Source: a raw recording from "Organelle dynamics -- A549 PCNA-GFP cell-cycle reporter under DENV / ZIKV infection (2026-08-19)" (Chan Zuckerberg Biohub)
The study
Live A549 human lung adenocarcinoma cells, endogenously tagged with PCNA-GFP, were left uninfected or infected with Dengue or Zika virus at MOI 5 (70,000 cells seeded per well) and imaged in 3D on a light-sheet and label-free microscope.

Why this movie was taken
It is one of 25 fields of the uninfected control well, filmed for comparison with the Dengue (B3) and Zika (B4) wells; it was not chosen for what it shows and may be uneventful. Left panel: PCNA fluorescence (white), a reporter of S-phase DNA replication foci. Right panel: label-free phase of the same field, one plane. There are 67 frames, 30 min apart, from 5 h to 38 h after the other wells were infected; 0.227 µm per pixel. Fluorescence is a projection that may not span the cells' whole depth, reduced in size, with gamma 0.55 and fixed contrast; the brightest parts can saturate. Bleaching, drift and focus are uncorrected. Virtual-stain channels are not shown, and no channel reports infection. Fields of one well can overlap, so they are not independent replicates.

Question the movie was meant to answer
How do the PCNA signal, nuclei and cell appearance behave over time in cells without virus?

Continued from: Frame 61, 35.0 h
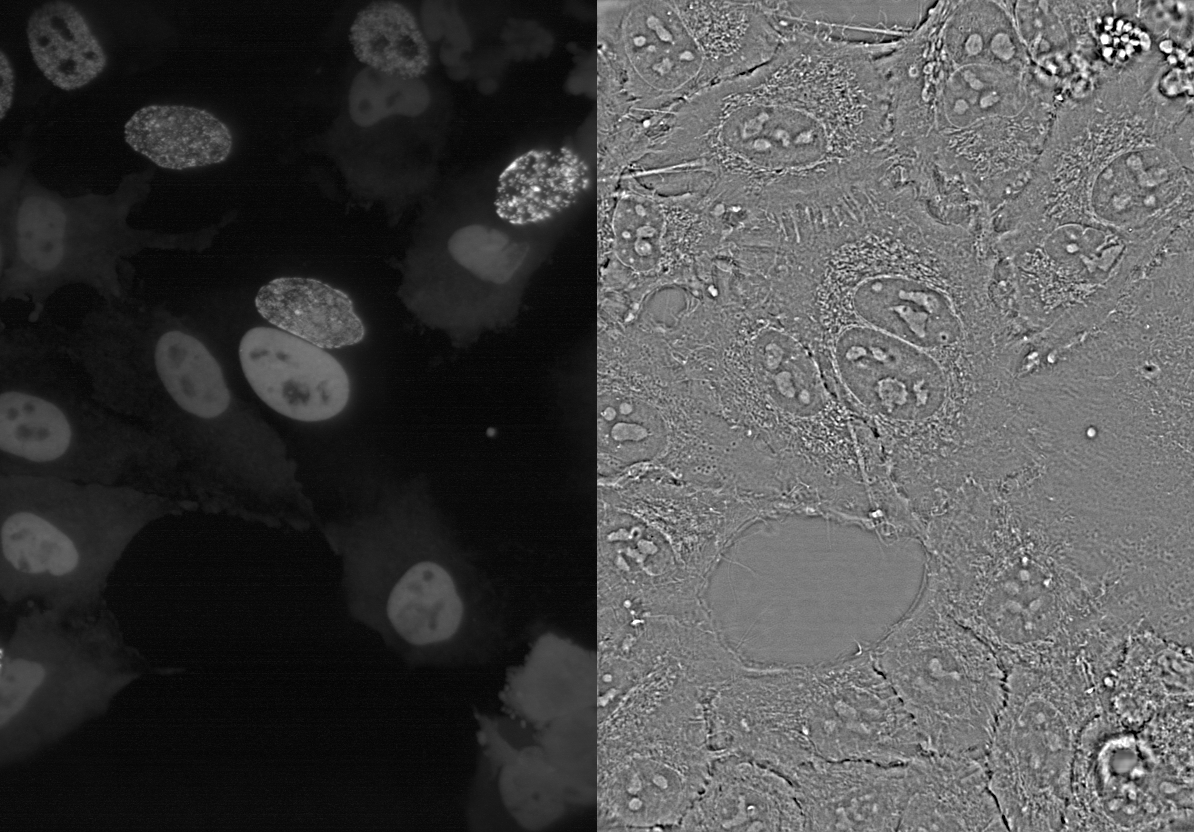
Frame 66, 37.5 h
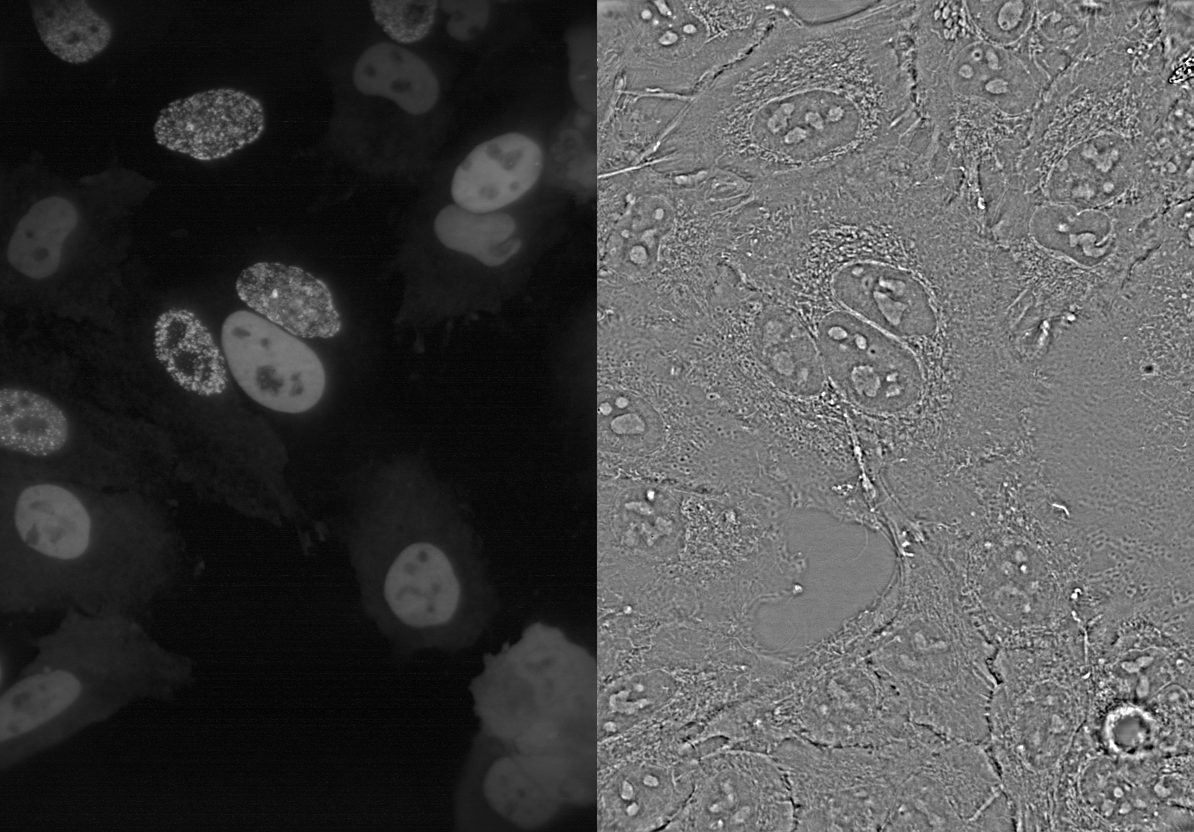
One of the G1 cells finally commits to replication. The nucleus left of the central pair, the lower daughter of the upper central division, is smooth at 35.5 h, shows faint spots at 36.0 h and is crowded with foci by 36.5 h, as origins fire and clamps load. Its G1 lasted about 23 h, some 12 h longer than that of its sister, which began replicating near 24 h. A left-edge nucleus gains foci by 37.5 h; it had been smooth since 5.0 h, so it waited at least 32 h in G1 or quiescence.

The late-S nucleus at right completes replication: its intense clusters thin to scattered spots at 36.0 h and vanish by 36.5 h over brighter nucleoplasm, again fitting terminal clamp unloading. It entered S near 21.5 h, so S lasted about 15 h.

The lobed nucleus is still replicating after about 20 h, and the lower central one stays smooth at 17.5 h, so the three touching nuclei remain unsynchronised. The left-edge cells push lamellae into the cell-free gap, reducing it to a notched crescent. At lower right, one recently divided body still holds largely diffuse PCNA, so its nuclear recovery seems slow.

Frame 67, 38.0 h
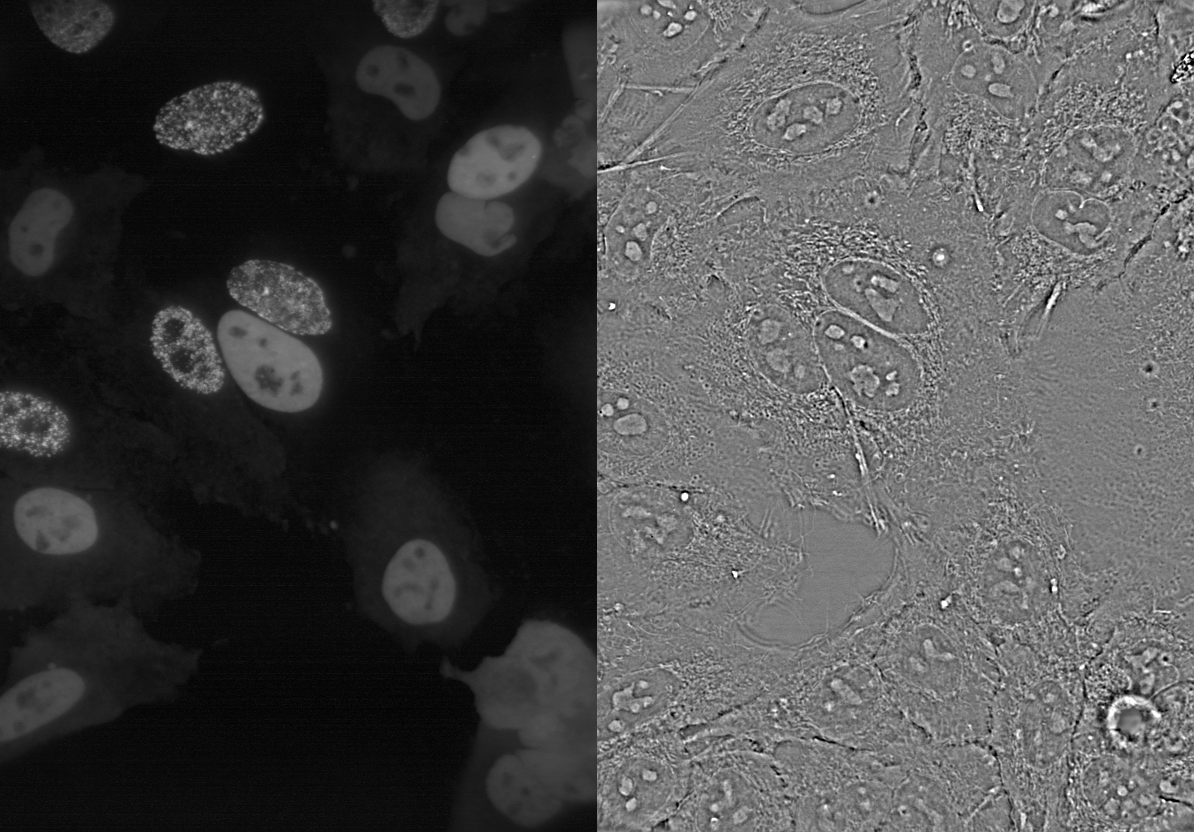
The left-edge nucleus moves further into S phase: the faint foci it had at 37.5 h are now sharp and bright around clear nucleoli, as expected when more clamps load onto newly fired origins. The G1 daughter beside the central pair keeps its dense foci. The two started S within about 1.5 h of each other, but they are not sisters: one was born near 13 h, the other was already in interphase at 5 h. The nucleus at the upper left edge, only about 6 h into S, dims as it slips out of view but keeps fine foci, so it is probably still in early S rather than finishing.

The lobed nucleus still replicates after about 21 h, while the lower central one remains smooth at 18 h, so its G2 delay or arrest is unresolved when the movie ends. Left-edge cells push lamellae farther into the cell-free gap, and the slow-recovering lower right cell extends a pointed process, favouring spreading over death. Without virus, these cells keep cycling and migrating to 38 h, with wide variation in phase lengths.

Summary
These uninfected A549 cells cycle asynchronously, and PCNA-GFP reports when each nucleus replicates. On entering S phase, nuclei turn from smooth to focal within about an hour as clamps load onto fired origins (for example 10.0–11.0, 16.5–17.5 and 36.0–36.5 h). The foci later coarsen, merge and abruptly vanish over a brighter nucleoplasm (7.0–9.5, 19.0–20.0 and 26.5–27.0 h), probably because the last forks terminate and release clamps. Cells then keep smooth G2 nuclei, usually for about 1.5–5.5 h, before rounding with PCNA throughout, as expected after envelope breakdown. Daughters bleb, spread and re-concentrate PCNA in new nuclei over about 1–2 h, though some are slower.

S phases followed from start to end lasted about 15–16 h in three cells. G1 ranged from about 5 h to 23 h in cells followed from birth, and two nuclei stayed smooth for at least 27 and 32 h before replicating. Meanwhile, cells migrate, bend their nuclei and extend lamellae, shrinking the main cell-free area in view from about 4,700 µm² at 5–14 h to a crescent of about 500 µm² at 37.5 h.

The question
This movie answers the question partly. It shows clearly that, without virus, PCNA alternates between smooth and focal nuclear states and disperses through the cell at mitosis (5.0–13.0, 19.0–20.5, 30.0–31.0 h). Most nuclei keep clear margins and nucleoli, bending reversibly during migration. Cells stay spread except around division, and rounding with blebbing is often normal mitotic behaviour, which matters when reading infected wells.

One cell probably dies without virus: at the lower edge it blebs from 15.0 h, shrinks to a compact refractile cluster by 19.5 h and leaves remains to 38 h. It was partly out of view and no death marker was used. One field with cells moving in and out, 30 min sampling and uncorrected focus cannot give population rates or show any virus effect.

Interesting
1. The lower central nucleus stays smooth for 18 h after S phase while its area grows from about 270 to 365 µm², and the lobed nucleus pressed against it replicates for about 21 h. This could mean G2 arrest, or exit without mitosis, beside a replication-stressed cell. The durations are fairly sure, the causes are guesses, and a shared cytoplasm is not excluded. A membrane label, FUCCI, DNA content, p21, γH2AX and phospho-RPA would test this.

2. Sisters can start S almost together or far apart. Two pairs enter within about 1–1.5 h of each other (G1 about 5 and 6.5 h, then 8 and 9 h; the first pair's second sister is less certain), but the upper central daughters enter about 12 h apart (24.0 and 36.0 h). In RPE1 cells, sisters' G1 lengths correlate only moderately and p21 raised by S-phase DNA damage can hold cells in G1 (PMC5364389). Unequal damage or p21 could act here, but nothing in the movie reports them; tracked sisters with p21, 53BP1 and CDK2 reporters would test it.

3. A cell without detectable PCNA-GFP divides at 28.5–29.0 h, with two chromosome bands visible in phase. It probably carries untagged PCNA, so this reporter would miss some cycling cells. I am confident of the division, not of the cause; PCNA immunostaining, EdU and genotyping would tell.

